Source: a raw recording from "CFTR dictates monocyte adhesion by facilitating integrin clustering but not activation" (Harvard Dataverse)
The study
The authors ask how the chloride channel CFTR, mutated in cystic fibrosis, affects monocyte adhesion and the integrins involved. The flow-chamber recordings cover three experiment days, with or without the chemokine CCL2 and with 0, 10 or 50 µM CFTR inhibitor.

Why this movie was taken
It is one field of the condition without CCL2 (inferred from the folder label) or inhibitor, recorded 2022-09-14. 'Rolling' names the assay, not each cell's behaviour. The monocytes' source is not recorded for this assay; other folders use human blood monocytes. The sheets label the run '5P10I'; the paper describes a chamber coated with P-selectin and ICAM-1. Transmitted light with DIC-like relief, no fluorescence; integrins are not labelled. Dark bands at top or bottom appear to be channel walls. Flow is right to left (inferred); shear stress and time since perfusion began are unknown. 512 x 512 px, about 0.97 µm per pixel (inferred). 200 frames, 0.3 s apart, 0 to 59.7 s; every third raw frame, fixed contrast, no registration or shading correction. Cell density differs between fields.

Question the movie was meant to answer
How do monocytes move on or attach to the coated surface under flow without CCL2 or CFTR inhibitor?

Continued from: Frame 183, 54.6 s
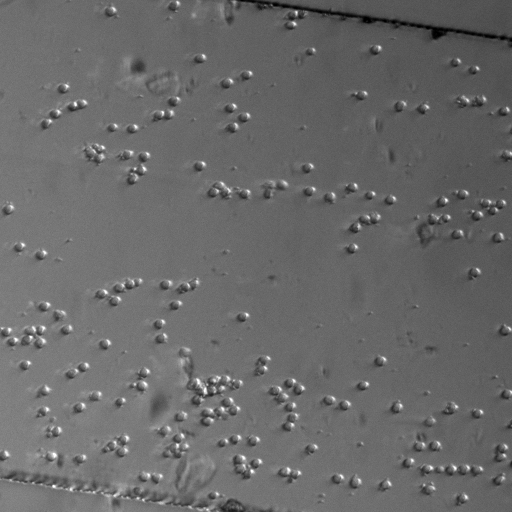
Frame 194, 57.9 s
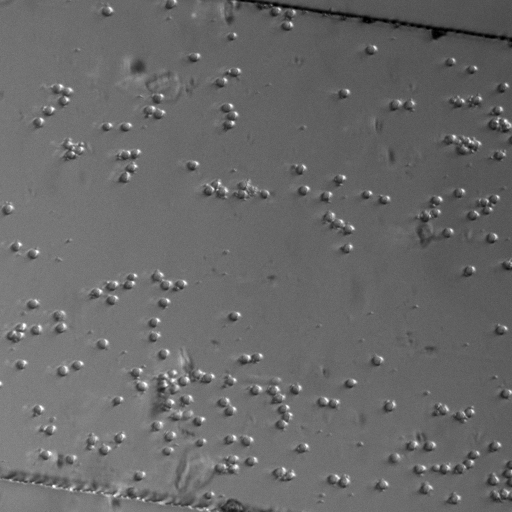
Recapture still decides whether slipping monocytes stay, and it fails for one heaped group near the lower wall. That group slips at about 55.5 s and its cells probably land roughly 70 µm downstream in front of other rollers by 55.8 s. They slip again by 56.4 s and are gone by 57.3 s, so landing beside adherent cells did not secure them.

The spread clump's dense core advances about 30 µm and packs into a column across the flow by 56.7 s, while a rear pair rolls only about 4 µm on its own wall bonds. A new clump enters upstream in the upper field by 55.8 s, divides, and its front part nearly stops after 57.3 s, probably as more cells engage P-selectin. Near the upper wall, a roller vanishes and probably reappears by 56.7 s about 65 µm downstream, without a neighbour.

Most singles roll at 1–3 µm/s. At least four downstream cells show no measurable displacement, one as its neighbour rolls about 7 µm. Without CCL2, rolling thus predominates; the held minority could reflect integrin grip, perhaps triggered by P-selectin itself, or many selectin bonds.

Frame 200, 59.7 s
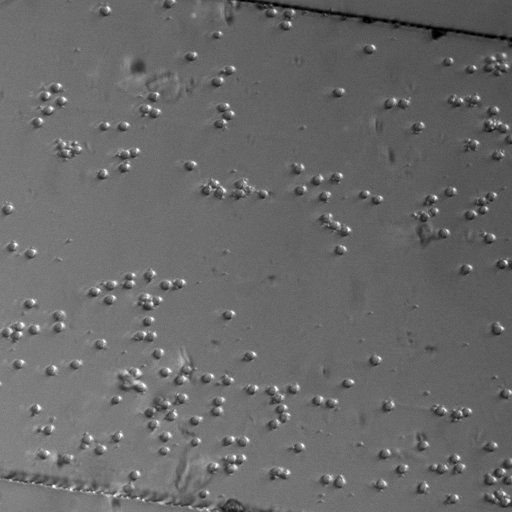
Wall grip and cell–cell grip compete to the end. By 59.1 s the spread clump's dense core divides: its upper part runs onto two slow cells ahead and heaps up around them, then blurs as it slips again by 59.7 s. The lower part lags, probably held by more P-selectin bonds per cell.

Adherent cells again mark where moving ones stop. One of a pair leaves in a streak at 58.2 s and probably lands about 100 µm downstream, beside a roller, by 58.5 s. A small group streaks past a lone roller at 59.4 s and appears as a compact cluster around another by 59.7 s, consistent with secondary capture. In contrast, a cell thrown forward from the upstream upper clump holds on bare surface from 58.8 s.

Most singles still roll at 1–3 µm/s, and four or five downstream cells show no measurable displacement, more than the two or three of the first seconds. Some rolling cells have therefore come to rest during the minute, though they remain a few per cent of those present. Rolling with slip and recapture dominates without CCL2; what role integrins play in the held minority would need blocking antibodies to resolve.

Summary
P-selectin probably catches monocytes through PSGL-1, whose bonds break at the rear as new ones form in front, so the cells roll. ICAM-1 offers a firmer hold if β2 integrins are active. From 0 to 59.7 s, more than 150 cells occupied the surface, mostly round and rolling at a median of 1.6 µm/s, most between 0.7 and 3.2 µm/s. One lone cell near the upper wall covered about 110 µm, averaging 1.8 µm/s, without arresting. Only 2–3% of tracked cells moved less than 1 µm in 3.9 s. This minority changed: some rollers came to rest (at about 16, 37 and 44 s), and one cell held for over 30 s before creeping away.

Clumps behaved differently, heaping, stringing out and slipping as drag exceeded their wall contacts. The large aggregate near the lower wall averaged about 16 µm/s between 18.9 and 31.5 s, then left the field by 36.6 s, leaving several cells behind. Many slipped groups were recaptured downstream, often beside adherent cells (27.3, 41.4, 59.7 s) but sometimes on bare surface (29.7, 58.8 s). Others were lost (33.0, 57.3 s). Arrivals replaced departures, and the median speed did not fall. One held cell appeared to start flattening.

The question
Without CCL2 or inhibitor, most monocytes roll slowly and few arrest. The movie answers the behavioural question fairly clearly, but the molecular one only partly. One cell of the close downstream pair stays within about 2 µm for the whole minute, withstands a collision at 47 s and loses about 15% of its relief, as if flattening; its partner drifts and is lost at 24.9 s. That favours integrin adhesion for this cell. It need not be basal activity: P-selectin alone activates β2 integrins on neutrophils, near the bound PSGL-1 within a second (PMC9692129), while slow rolling needs only partly activated integrin and arrest a high-affinity state (PMC3983478). For the other held cells, selectin bonds and integrin grip remain indistinguishable.

A second field of the same condition gave a similar held fraction, about 3%. In one field with CCL2 from the same day, about 84% of tracked cells moved less than 1 µm in 3.9 s and many were flattened. This suggests that CCL2 supplies what most cells here lack, but it is one field, with unknown shear and time since perfusion began. Nothing here tests CFTR.

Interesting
1. Adhesion differs between adjacent cells under similar flow: one held and probably flattened, its partner drifted on a beaded strand and let go. Receptor number, integrin activity induced by P-selectin or a local coating patch could explain this. I am confident of the difference, fairly sure of the flattening and unsure of the cause. Test with β2-blocking antibodies, P-selectin-only coatings and activation-state antibodies after tracking. Membrane dye would show whether the strand, which lay behind the cell until 22.2 s and in front by 23.1 s, is a tether turning into a sling, as in neutrophils (PMC4928115).

2. Clumps travel faster and less steadily than singles, yet shed cells that keep rolling (36.6, 54.6 s). Wall bonds can therefore outlast cell–cell links, while stacking probably adds drag. I am fairly sure of the behaviour. Clumping may be a preparation artefact or platelet-mediated; stain for CD41, compare filtered suspensions and image from the side.

3. Moving cells often stop beside adherent ones (50.4, 58.5, 59.7 s), suggesting secondary capture or sheltered flow. Confidence is low, because occupied sites are common, identities are inferred across 0.3 s gaps and bare-surface landings occur. Compare landing positions with randomised ones, block L-selectin or PSGL-1, and substitute cell-sized inert beads for neighbours.

